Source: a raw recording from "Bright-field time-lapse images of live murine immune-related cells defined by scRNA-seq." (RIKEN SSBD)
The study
The depositors filmed single live mouse cells, then isolated each with an automated cell picker and profiled it by single-cell RNA sequencing, which gave its type. One set covers three cell lines (T cell, leukemia, hematopoietic progenitor); the other covers primary blood CD4+ T, CD8+ T and B cells.

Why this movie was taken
It is one of many recordings made to pair label-free images of live cells with a sequencing-defined type. This cell was assigned to the leukemia line; the three lines were imaged as a mixture (inferred from the file name). Single panel, greyscale bright field, one focal plane, Nikon Ti2-E, 20x objective. There is no reporter: brightness is optical contrast and depends on focus. 30 frames, 1 min apart, 0 to 29 min; no printed clock or scale bar. The field is a 32 x 32 µm crop, enlarged 4x to 0.08 µm per pixel, so fine detail is limited. The crop appears to be re-centred on the cell in each frame (inferred), so travel across the dish cannot be read. No treatment, stimulus or control is recorded; medium, temperature and substrate are unknown.

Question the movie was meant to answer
What do the shape, outline and internal texture of a cell of this type look like in bright field, and do they change over about half an hour?

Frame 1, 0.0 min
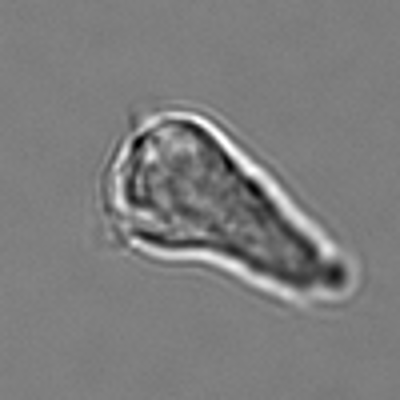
This is a single mouse leukemia-line cell, a blood-lineage cell whose shape is set by the actin cortex under its membrane. In migrating leukocytes generally, branched actin pushes out a thin, broad front, while myosin II contracts the rear into a narrow tail, the uropod, and the nucleus usually rides ahead of that tail. Such polarity can arise without an external cue, and none is recorded here.

The cell is already strongly polarized: it is roughly 20 µm long and 9–10 µm wide at its broad end, and tapers to a tail tipped by a small, dense knob. The broad end has an irregular margin with faint, thin folds or edges beyond the dense body, as expected of a ruffling lamellipodium, so it is probably the front and the knob probably a uropod or a retracting adhesion. One frame cannot prove direction; because the crop is re-centred on the cell, travel has to be judged against the fixed background grain. The smooth, continuous outline shows no widespread blebbing and suggests an intact cell. The mottled interior mixes nucleus and organelles, and I cannot place a nuclear border with confidence.

The recording asks whether this shape and texture are stable over half an hour or are continually rebuilt, as active front–rear remodelling would predict.

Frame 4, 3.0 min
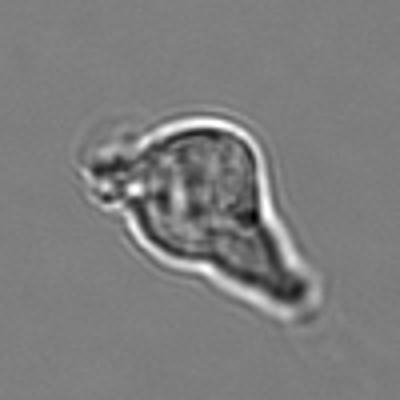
The cell crawls with its ruffled end leading and rebuilds that end from minute to minute. Against the fixed background grain the body moves about 10 µm toward the broad end in three minutes, slowing from about 6 to under 2 µm/min, and the knobbed tail follows, so the broad end is the front. By 1 min that front has narrowed to a dense spike and run ahead of the tail, stretching the cell from about 21 to 28 µm, with a small clear bulge, a bleb or side ruffle, on one flank. By 2 min the bulge is gone, the front has dropped back 3–4 µm and spread into a folded, ruffling fan, and the tail has caught up. By 3 min the fan has shrunk to a compact, crumpled knot, probably because its sides failed to adhere and folded in. Such fast remodelling fits actin that turns over in seconds, as at the front of other leukocytes.

The tail narrows by 2 min and the body behind the front rounds up, consistent with myosin II drawing the rear up and squeezing cytoplasm forward. Faint threads now trail from the tail tip over ground it has just left, as retraction fibres would. The dark spot near the tail neck could be a vesicle or a membrane fold.

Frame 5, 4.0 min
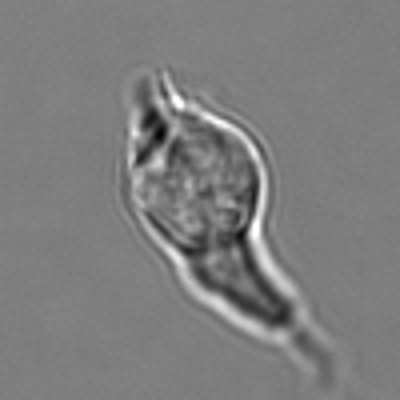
The cell turns its front while its rear keeps the same heading and is drawn along. The crumpled knot on one side of the body is gone, and folded, pointed processes now rise from the body about 60° around from it, nearly opposite the tail. The body moves about 4 µm, and its path bends toward these processes. Either actin assembly shifted to a new part of the cortex or the old ruffle swung round; one-minute sampling cannot separate these. Steering by replacing or reorienting protrusions is common in migrating leukocytes.

The cell has stretched again, from about 22 to 29 µm, partly because the tail tip has drawn out into a thin, blurred strand about 5 µm long. The dense tail end has itself advanced about 3 µm, and the strand lies over ground the tail had just crossed. It is probably membrane still stuck there as the cell pulls away, although active extension of the tail could look similar. Front–rear polarity thus persists, but the front's direction is not fixed.

A waist now sets the rounded body off from the tail, perhaps where the nucleus ends. The dark spot remains at this bend, which favours a membrane fold over a moving vesicle.

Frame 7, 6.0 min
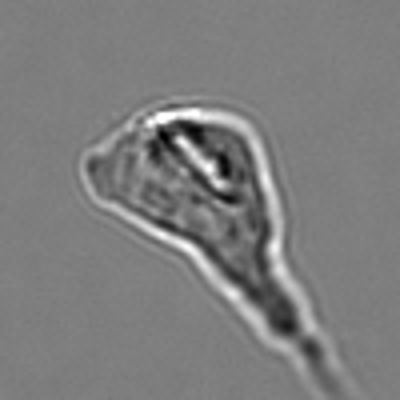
The cell makes a fast advance, about 20 µm in two minutes, as it turns its narrow, spiky front into one broad leading edge. The whole cell moves along its front–rear axis, and the dense tail end follows at nearly the same pace, so front extension and rear retraction are matched. By 5 min, crumpled edges span almost the whole side opposite the tail, and the front has widened from about 11 to 15 µm. This suggests that actin assembly spread along the front rather than simply moving to a new spot. By 6 min the margin is mostly smooth, with one blunt lobe to the side. A sharp ridge about 5 µm long now lies over the body, probably a ruffle swept rearward; a closing macropinocytic cup or a crease in the body could look similar.

The rear narrows as the front widens, consistent with contraction moving cytoplasm forward. Its thin strand now runs out of the crop. If its tip is still stuck, the strand has lengthened by up to about 19 µm with the tail's advance; otherwise it is being dragged.

The waist vanished by 5 min, so it was a passing constriction, weakening my suggestion that it marked the nucleus's end.

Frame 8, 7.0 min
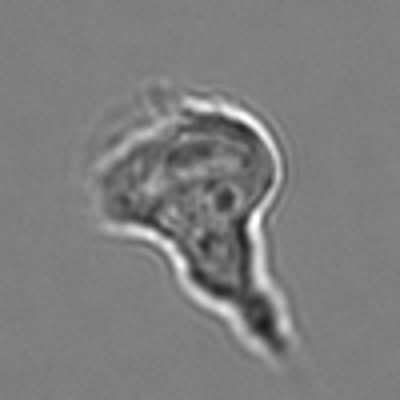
The cell stops advancing just as it pushes a new thin sheet out at the front, so protrusion alone does not carry it forward. After covering about 20 µm in two minutes, the body shifts only about 2 µm, sideways and slightly toward the tail. The sheet probably found little grip, or the rear was held back.

At the front, the smooth margin and blunt lobe give way to faint veils reaching 2–3 µm past the dense body on one side, so protrusion is again concentrated there. The opposite shoulder has rounded out above a renewed constriction, consistent with cytoplasm being squeezed forward. The tail, which ran out of the crop at 6 min, now ends in a short, dense stub with only a faint thread beyond it. The strand has broken, thinned or left focus; because the tail end has not moved forward, nothing shows that it was released.

The sharp ridge is gone within a minute, so a ruffle or fold is likelier than a lasting structure. A round, rimmed body about 1.5 µm wide now lies near its former rearward end. It could be a macropinosome sealed from that fold, but an older vacuole coming into focus would look the same.

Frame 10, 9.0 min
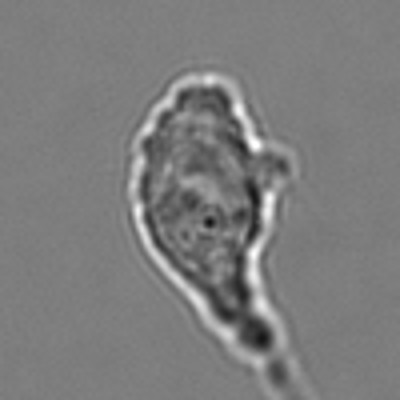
The cell abandons its broad, sideways front, slips back toward its tail and gathers itself into a streamlined body. By 8 min the veils are gone and the whole cell, tail included, has moved about 4 µm rearward; by 9 min it has regained only about half. Probably the front lost its grip while the rear was still attached and under tension, although passive drift of a loosely held cell could look similar. The veils leave a blunt side lobe, which merges into a smooth oval as the cell narrows from about 15 to 10 µm. Probably actin assembly there ceased and cortical tension drew the lobe in. A blunt cap now tips the front, and a small ruffle or bleb stands on the opposite flank, so new protrusions keep being tried.

The rear strand again runs out of the crop, now thick and beaded. The beads could be cytoplasm pinched into packets by membrane tension or contraction.

The rimmed body seems to persist, its dark core shrinking from about 1.3 to 0.8 µm. That favours a vesicle over a transient fold; a maturing macropinosome could shrink this way, but the core also darkens, so a focus change could mimic it.

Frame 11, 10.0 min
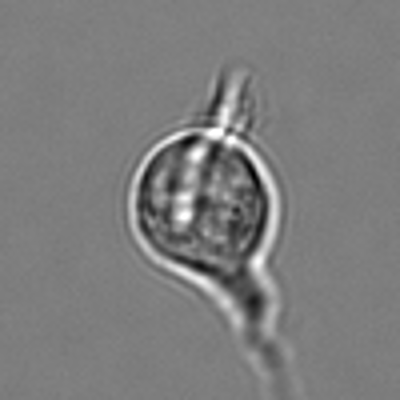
The cell rounds up within a minute and swaps its broad, blunt front for one narrow fin, while the rear stays drawn out. The long oval body, with its side ruffle, becomes a smooth, nearly round one about 10.5 µm across. Its projected area shrinks, so it has probably thickened as cortical actomyosin tension rose or adhesion to the substrate loosened.

At the front, a process about 4–5 µm long and 2–3 µm wide, with blurred, parallel edges, now stands out from the body. A high-contrast ridge runs from its base back over the body for 5–6 µm. Both are probably parts of one actin-rich sheet seen edge-on as it rises out of focus, like the ridge at 6 min, although a deep membrane crease would look similar.

The beaded rear strand still leaves the crop, so the cell is not fully retracting. A small dark spot remains, but it has shifted and lost its clear rim, so I can no longer follow the vesicle confidently.

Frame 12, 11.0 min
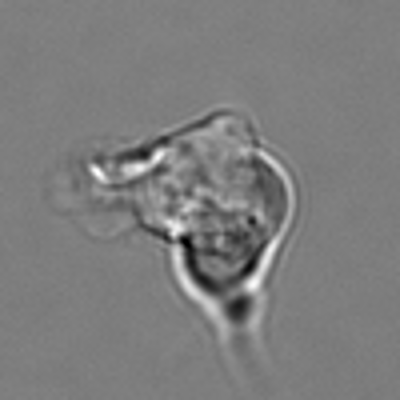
The cell breaks out of its rounded state within a minute and spreads a broad, folded front, yet it gains no ground, so this spreading grips poorly. The body slips about 3–4 µm toward the tail; since 6 min it has been set back about 13 µm in all. Slack front adhesion with a rear still under tension would explain this, although passive drift remains possible.

The narrow fin and the ridge are gone. In their place an angular, granular region about 12 µm wide spans the side away from the tail and extends over one flank, where a sharp fold about 6 µm long and faint veils reach 3–5 µm farther. The fin probably unfolded or settled as a sheet, fitting my edge-on reading, but new actin assembly could equally have replaced it.

The spread margin is thin and dark, while the rear keeps its thick bright rim, suggesting a flattened front joined to a still rounded rear. Mottled contents reach into the front, so organelle-bearing cytoplasm has probably entered it. The sharp corners and folds argue against a simple pressure-driven bleb.

The rear strand still leaves the crop, blurred and less beaded, so any packets were short-lived or are now out of focus. The small dark spot persists, sharper and slightly displaced, probably a granule or vesicle.

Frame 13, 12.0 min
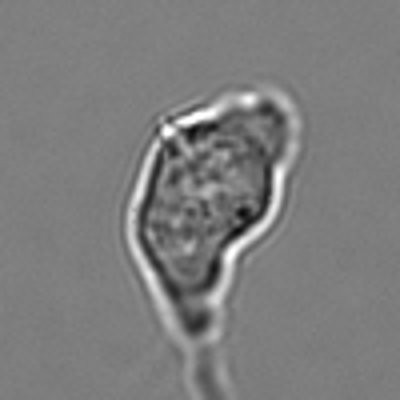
The cell withdraws the flank it had spread a minute ago and starts to travel again on a new heading, toward the opposite shoulder. The body moves about 6 µm, roughly as far sideways as forward, so the change of front becomes a real change of course. The sharp side fold and faint veils are gone. That flank is now smooth, and the cell has narrowed from about 16 to 12 µm while the body has lengthened toward the front. Probably the sheet adhered poorly and was pulled in by cortical tension, although it could have folded over the top. A bright point about 1 µm wide at the front corner, with a short crease running inward, may be its crumpled remnant.

A blunt, soft-edged lobe now stands on the other shoulder. Its smooth outline could mean a bleb or a thick actin-filled pseudopod. The thick bright rim has returned around most of the cell, suggesting the flattened front has thickened again.

One flank bends inward above a longer neck, probably where the rear is contracting, while the strand still leaves the crop. The dark spot persists near the same flank, favouring a lasting granule or vesicle.

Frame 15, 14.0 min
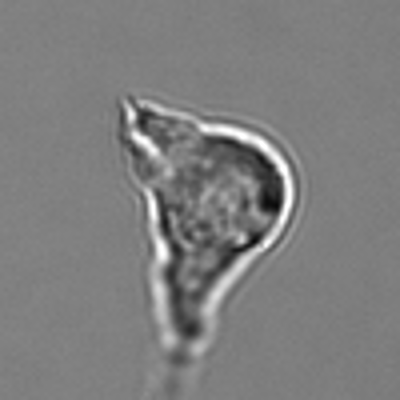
The cell travels about 14 µm in two minutes along its new heading, while its visible protrusions shift to the shoulder it is turning away from. At 13 min the smooth lobe has given way to crumpled ruffles about 11 µm across, with an upright spike at the lobe's shoulder and a faint veil at the other. By 14 min only the veil's side still protrudes, as a pointed, folded wedge with a sharp ridge, while the opposite flank is smooth and round. The body nevertheless keeps moving toward that round flank, so the most conspicuous protrusion does not set the course here. Probably several actin-driven protrusions compete, and the wedge may be a poorly attached remnant, although the sheet may simply have folded sideways.

The rear has become a straight-sided cone and advances as far as the body. Its strand almost vanished at 13 min and is only a faint blur at 14. It has probably let go, been paid out thin or left focus; which is unclear, but the rear is not held in place.

A rounded mottled region sits ahead of the cone, bordered behind by granules; it may be the nucleus. The small dark spot has blurred, and I cannot equate it with the larger dark patch now under the round flank.

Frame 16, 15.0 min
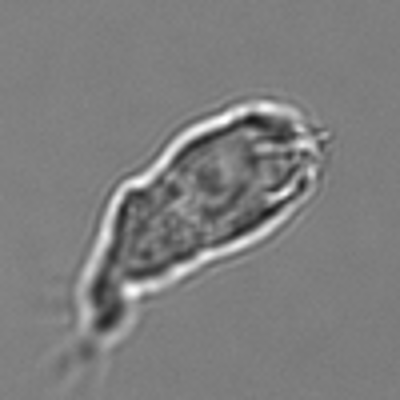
The cell turns as a whole within a minute: the folded wedge is withdrawn, the flank that was smooth and round becomes the front, and the body elongates along a new axis about 35–45° from the old one. The body swings about 9 µm, almost all sideways, while the tail knob shifts only about 3 µm, so the cell pivots about its rear, which is probably attached for the moment. Spiky ruffles and two longitudinal folds, probably actin-rich sheets folding back, now crowd the new tip, while both sides are smooth and taut. The front thus catches up with the direction the body was already taking.

The body has slimmed from about 11 to 9–10 µm, and its rear corner narrows abruptly into a bent, off-centre tail, probably a contracting uropod. Faint, diverging threads beyond it look like retraction fibres, so some attachment probably persists.

A smoother zone with a dark spot about 2 µm wide lies in the front half, with granular cytoplasm behind. This could be the nucleus and a nucleolus ahead of the organelles, but a vacuole or surface fold could look similar.

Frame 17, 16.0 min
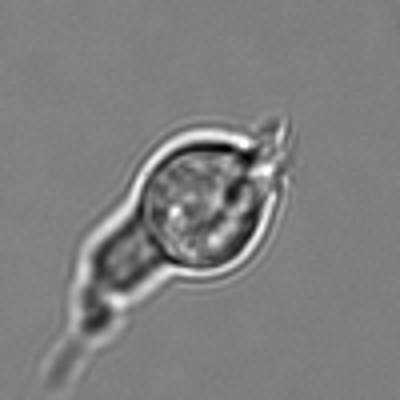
The cell surges forward about 10 µm in a minute while it rounds up, so rounding need not mean stopping. Front, body and tail knob all advance by 10–12 µm along the axis set at 15 min. Unlike at 10 min, only the front two-thirds rounds: the tapered body gathers into a sphere about 10 µm across, and its former rear becomes a neck about 5 µm wide. Granules that filled the rear at 15 min are now mostly in the sphere, leaving the neck smoother, so contraction probably squeezed organelle-rich cytoplasm forward. The sphere's edge continues as a sharp arc across the neck's mouth, suggesting a thick body bulging above a thinner tail; a constricting cortical band could look similar.

Protrusion shrinks to a crumpled crown of ruffles about 5–6 µm across, still opposite the tail. A dark cleft runs inward from the crown, probably a membrane fold. The smooth zone and dark spot of 15 min can no longer be followed, so my nucleus reading gains no support.

The dense tail knob persists, and a thicker, blurred strand replaces the faint threads beyond it. The knob has left its old site, so only this strand can be holding the cell; if it is still attached, it has been stretched or drawn out by the surge.

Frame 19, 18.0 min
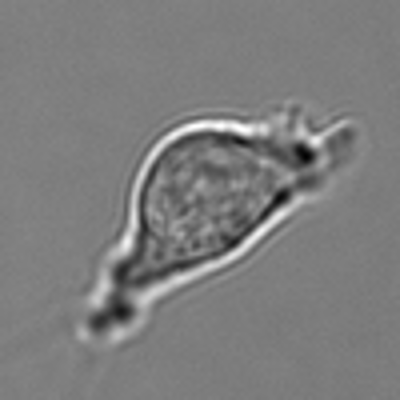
The cell springs back toward its tail as it reopens its rounded body into a broad front, and then stays put while that front narrows to one pointed process. By 17 min the body has moved about 8 µm rearward and the tail knob about 12 µm, along the line of the strand seen at 16 min, and the thick strand is gone. Probably the strand was attached and stretched by the previous surge, then recoiled or was reeled in by myosin II; drift of a loosely held cell cannot be excluded. Faint, diverging threads beyond a beaded knob suggest some attachment remains.

At 17 min the sphere has become a lopsided dome, arched on one flank and straight on the other, with ruffles across about 11 µm. By 18 min the front tapers to a dense knot bearing a process about 4 µm long, where a shorter spike stood a minute before, with a few ruffles beside it. Probably that protrusion outlasted its neighbours, although folding of the broad sheet could look similar.

The neck narrows and then blends into a tapered rear, where small granules reappear, so the organelle clearance at 16 min was temporary. A rounded, finely mottled zone ahead of them, with a faint rear edge, revives the nucleus reading; the arc at 16 min may have been this border rather than a cortical band.

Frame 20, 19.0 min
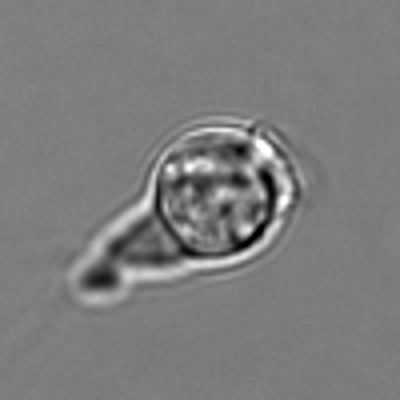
The cell rounds up for the third time, after 10 and 16 min, by bringing its rear forward rather than by giving up ground at the front. The tail knob advances about 11 µm in a minute and the front edge still gains about 4 µm, so the cell shortens from about 28 to 21 µm while its body moves about 9 µm forward. Such rear retraction is the step in which leukocyte uropods release and follow (PMC3428288); myosin II probably drives it, though detachment of a stretched rear could also let the cell round up. The body gathers into a sphere 10–11 µm across.

The pointed process is gone, and the front keeps only a thin crescent 1–2 µm wide, with a small sharp fold and a very faint veil beyond it. This could be a collapsed ruffle hugging the body or a new sheet starting.

The rear becomes a smooth cone ending in one dense knob, its granules apparently swept forward again. The dark arc across its mouth continues the sphere's outline, so the arc at 16 min was more likely the edge of a thick body than the nuclear border I favoured at 18 min. Coarser internal contrast fits thickening, and bands across the body may be surface folds; focus may contribute. Barely visible threads behind the knob leave tethering uncertain.

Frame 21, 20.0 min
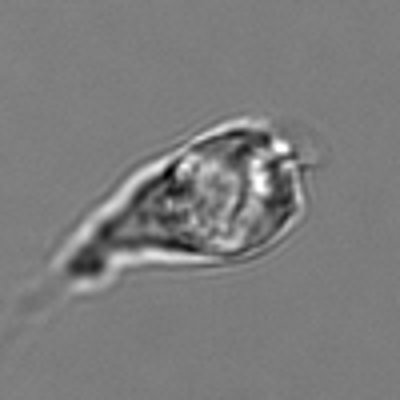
The cell pauses in place and changes shape without truly spreading: the sphere becomes a wedge whose taut sides run straight into the tail, but its projected area stays about the same, so the body is probably still thick. Front, body and tail each shift by only 1–2 µm. The thin crescent has become an angular front about 8–9 µm wide, with sharp corners, a short spike and a very faint veil. These facets suggest actin-supported sheets under tension rather than a pressure-driven bleb.

Granules return to the tail cone as the dark arc across its mouth disappears. This supports the arc being the edge of a thick body, and suggests that organelles flow back when contraction eases. A curved line about 5 µm long now bounds the finely mottled middle on its front side. It could be the nuclear border, but a surface fold would look similar.

Behind the knob, blurred, diverging strands again run toward the crop edge. They may be attached fibres that came back into focus or newly drawn membrane.

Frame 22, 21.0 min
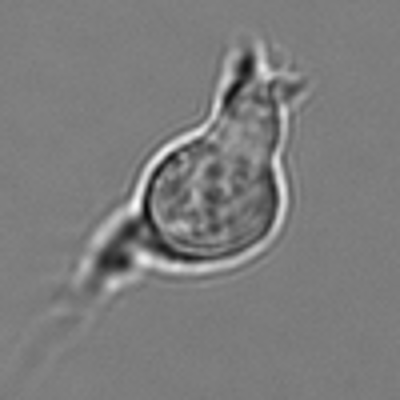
The cell rounds its body again but this time extends a large protrusion too, so contraction and front extension can coincide. The body itself gains no ground, slipping back about 3 µm. The angular front is gone. A tapering process about 7 µm long and 5 µm wide at its base now points about 50° away from the old front, ending in a dense spike and a small side fin. The fin and spike suggest actin-rich sheets. The smooth-sided stalk, filled with finer-textured cytoplasm, could also be pushed out by pressure from the contracting body.

The tail keeps its old direction and its knob moves only about 1 µm, so the cell is bent, steering from the front around a rear that is probably attached for the moment. Blurred strands still leave the crop.

The sphere, about 11 µm across, again forms a dark arc at the tail's mouth, as expected of a thick body. Several round dark spots about 1 µm wide appear inside it. They could be nucleoli or the condensed chromatin clusters typical of mouse nuclei, but granules in focus would look similar. The inner arc near the rim may be nuclear envelope or an optical fringe.

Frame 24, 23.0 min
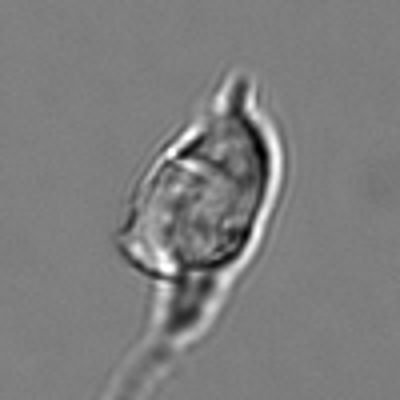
The cell moves bodily into the direction of its long process, covering about 23 µm in two minutes, so this protrusion was followed rather than given up. By 22 min the process has merged into a blunt dome about 10 µm wide whose leading edge lies about 8 µm beyond the old process tip. Small folds run along one flank back toward the rear, and a faint arc, perhaps a thin veil, lies 2–3 µm ahead. By 23 min that flank is smooth and a spike about 3 µm long tips the front. Cytoplasm probably flowed into the process once it gripped, with the rear released and pulled along.

The opposite flank now has a thin, sharp-edged flap about 6 µm long near the tail neck and a curved ridge across the body. Both are probably edges of one actin-rich sheet, new or swept back from the front; a membrane crease could look similar. Protrusion is thus less confined to the front than earlier notes implied.

The tail end advances as far as the body and swings into line behind it, so the cell is not pivoting about a fixed point. A thicker, continuous strand still leaves the crop, either drawn out from an old attachment or dragged along. The dark spots do not keep their arrangement, so they cannot identify the nucleus.

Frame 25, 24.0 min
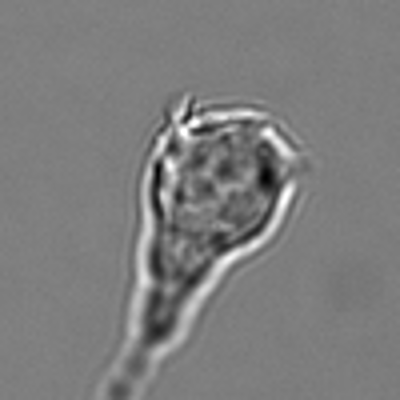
The cell advances another 9 µm and spreads into a broad front as it loses the sheet beside its tail, so protrusion near the rear was brief and front–rear polarity is restored. The front spike is not so much pulled in as overtaken: the new leading edge lies about 7 µm ahead of where its tip was. This flattened edge is about 11–12 µm wide, with crossed folds about 2 µm long at one corner and a faint, blunt point at the other. Probably two small actin protrusions now compete there, though the folds could be remnants of collapsed ruffles. The flap's flank is smooth and taut, with a narrow double line just inside it; the sheet may have folded down onto the body there.

The dark arc across the tail's mouth disappears as the rear becomes a granule-filled funnel, repeating the change at 20 min and fitting organelle return as contraction eases. The tail end follows by about 7 µm, and the strand behind it still leaves the crop and is beaded again, so beading recurs. A dense spot behind the blunt point could be a granule or the base of a fold.

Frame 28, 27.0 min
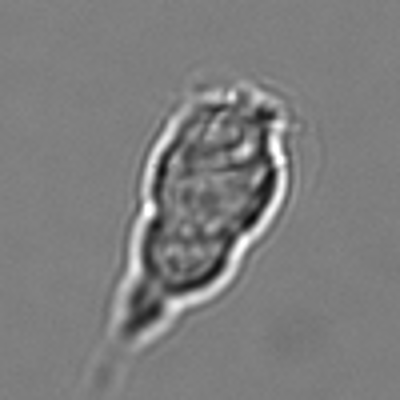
The cell halts for two minutes as its ruffling fades, then moves off again when ruffles return, so here protrusion and travel start together. From 24 to 26 min the body drifts by only 1–2 µm. By 25 min the crossed folds are gone, and the blunt point opposite has become a pair of spiky ruffles. By 26 min these too have gone, leaving a smooth teardrop about 12 µm wide, probably as cortical tension drew the last sheets in; the tail end slips back about 3 µm, and the front–rear axis persists even without visible protrusion.

By 27 min crumpled ruffles about 7 µm wide cap a longer, narrower body, which has advanced about 6 µm along that axis. A faint arc beside them may be a thin veil. Transverse ridges behind the cap are probably ruffles folding rearward or membrane creases.

A waist now sets off a rounded, granule-filled rear lobe, perhaps from a contracting cortical ring; a wide nucleus ahead of it could give a similar shape. The dark arc returns at the tail's mouth with granules just ahead of it, so the arc need not mean that organelles were swept far forward. The blurred strand still leaves the crop.

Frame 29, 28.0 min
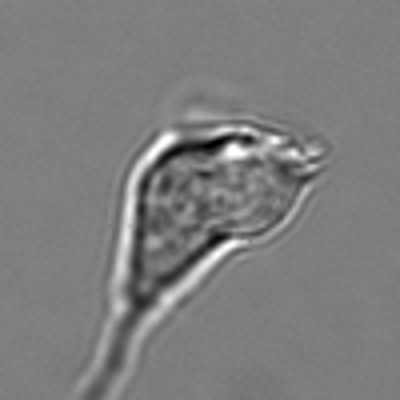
The cell swings its protrusions toward one shoulder within a minute and relaxes the waist, but it keeps travelling about 5–6 µm/min along its old axis, with the tail following, so the reshaped front has not yet changed its course. The ruffled cap is gone from the old leading side, which is now mostly a smooth edge with a blurred veil 2–3 µm beyond it, probably a sheet lifted out of focus. Folded, spiky ruffles crowd a new tip about 30–40° around.

Beside that tip, a rounded lobe about 6 µm wide has a much weaker rim than the rest of the cell, suggesting that it is thin and spread. Fine-textured cytoplasm fills it. Its smooth outline fits either an actin-supported pseudopod or a bleb.

The rear lobe and the dark arc disappear into a mottled, straight-sided funnel, so the waist was probably a passing contraction rather than the outline of a wide nucleus. The strand leaving the crop is now continuous and sharper. Cytoplasm may have entered it as the rear relaxed, or it may be stretched by the advancing cell, although better focus contributes.

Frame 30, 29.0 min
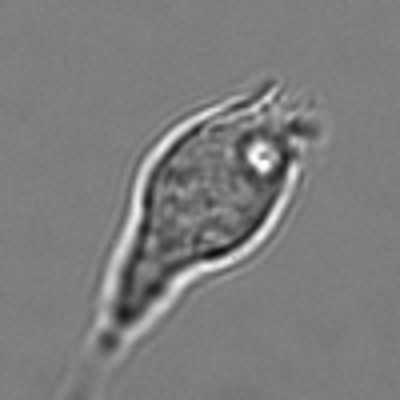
The cell pulls in its side lobe and lifted veil and gathers protrusion at one front in line with its tail, so the sideways turn of protrusion at 28 min did not hold; the body moves on slowly, by about 2 µm, on its old heading. The lobe's weak rim has become a thick one on a smooth, taut flank, suggesting that cortical tension drew it in and thickened it. A spike about 3 µm long and small, blurred ruffles now crowd the tip.

Just behind them is a new bright, ring-like structure about 2.5 µm wide with a dark surround. It is probably a cup closed by folding ruffles or a fresh macropinosome, but a knot of folded membrane could look similar, and the recording ends before its fate is clear.

The tail neck lengthens and shows dense spots, while the strand beyond fades to a blur, so it has thinned or left focus; release is unproven.

Over half an hour, outline and texture changed almost every minute. The cell kept one ruffling and one tapered end, but that axis turned by roughly 95°, and the body ended about 83 µm from where it began.

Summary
This single leukemia-line cell crawls like a motile leukocyte. Against the fixed background grain it ends about 83 µm from its start after a path of about 160 µm, a mean of 5–6 µm/min, close to the roughly 5 µm/min, stop-and-go migration of activated human T cells on ICAM-1 (PMC3428288). It mostly travels ruffled end first with the narrow, knobbed end behind. Actin and myosin II probably drive this, although neither was labelled. Individual ruffles, spikes and veils usually last a minute or two.

Travel comes in bouts. The cell moved about 34 µm by 6 min, slipped back about 13 µm by 11 min, then advanced about 33 µm on a new heading by 16 min. It sprang back about 10 µm by 18 min, moved up 9 µm by 19 min, paused until 21 min, and covered about 32 µm by 24 min. Ruffling faded and the cell halted until 26 min, then both resumed. The body rounded at 10, 16, 19 and 21 min, during slips, surges and pauses alike, so rounding does not mark a stop.

The two ends kept their identities while the axis turned roughly 95°, mostly by 15 min.

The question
The movie answers it clearly for this cell's outline, partly for its internal texture, and not for the cell type. The cell is polarized, with a ruffled front and a tapered, knobbed tail (0, 15, 29 min). Its outline changes almost every minute, from oval (9 min) to a sphere with a long process (21 min).

The interior is mottled and granular. It also changes as the cell rounds and spreads, but one focal plane mixes real rearrangement with thickness and focus, and I never identified the nucleus securely. Two other leukemia-line recordings also show elongated, travelling cells, while one T-line and one progenitor cell stay more compact and move less; so few cells cannot show which features are typical.

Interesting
1. A strand trails the tail through much of the movie, at times beaded (9, 24 min). The tail end itself travels about 75 µm, so the cell is not tied to one spot, but the rearward slips at 8–11 and 17 min and the pivot at 15 min suggest that the strand or tail sometimes sticks and pulls back. I am moderately sure of intermittent attachment, less of beading's cause; drift during slips is possible. Uncropped imaging with a membrane dye, adhesion-blocking substrates and strand cutting would test this.

2. Protrusion and travel are only loosely linked. A broad sheet gained no ground (7, 11 min) and a side wedge did not set the course (14 min), yet the long process of 21 min was followed by a 23 µm run. Whether a protrusion grips may decide this. I am fairly sure of the movements, less of the cause. Imaging actin with adhesion sites at seconds per frame would test it. A bright ring behind the ruffles at 29 min could also be a macropinocytic cup, with low confidence; fluorescent dextran would test that.

3. Repeated rounding sometimes coincides with granules leaving the tail (16, 19 min) and returning on reshaping (18, 20 min). Contraction pulses may move cytoplasm, although 27 min weakens the link. I am fairly sure of the shape changes, less of flow. Faster 3D imaging of labelled myosin and organelles, with myosin inhibition, would test it.

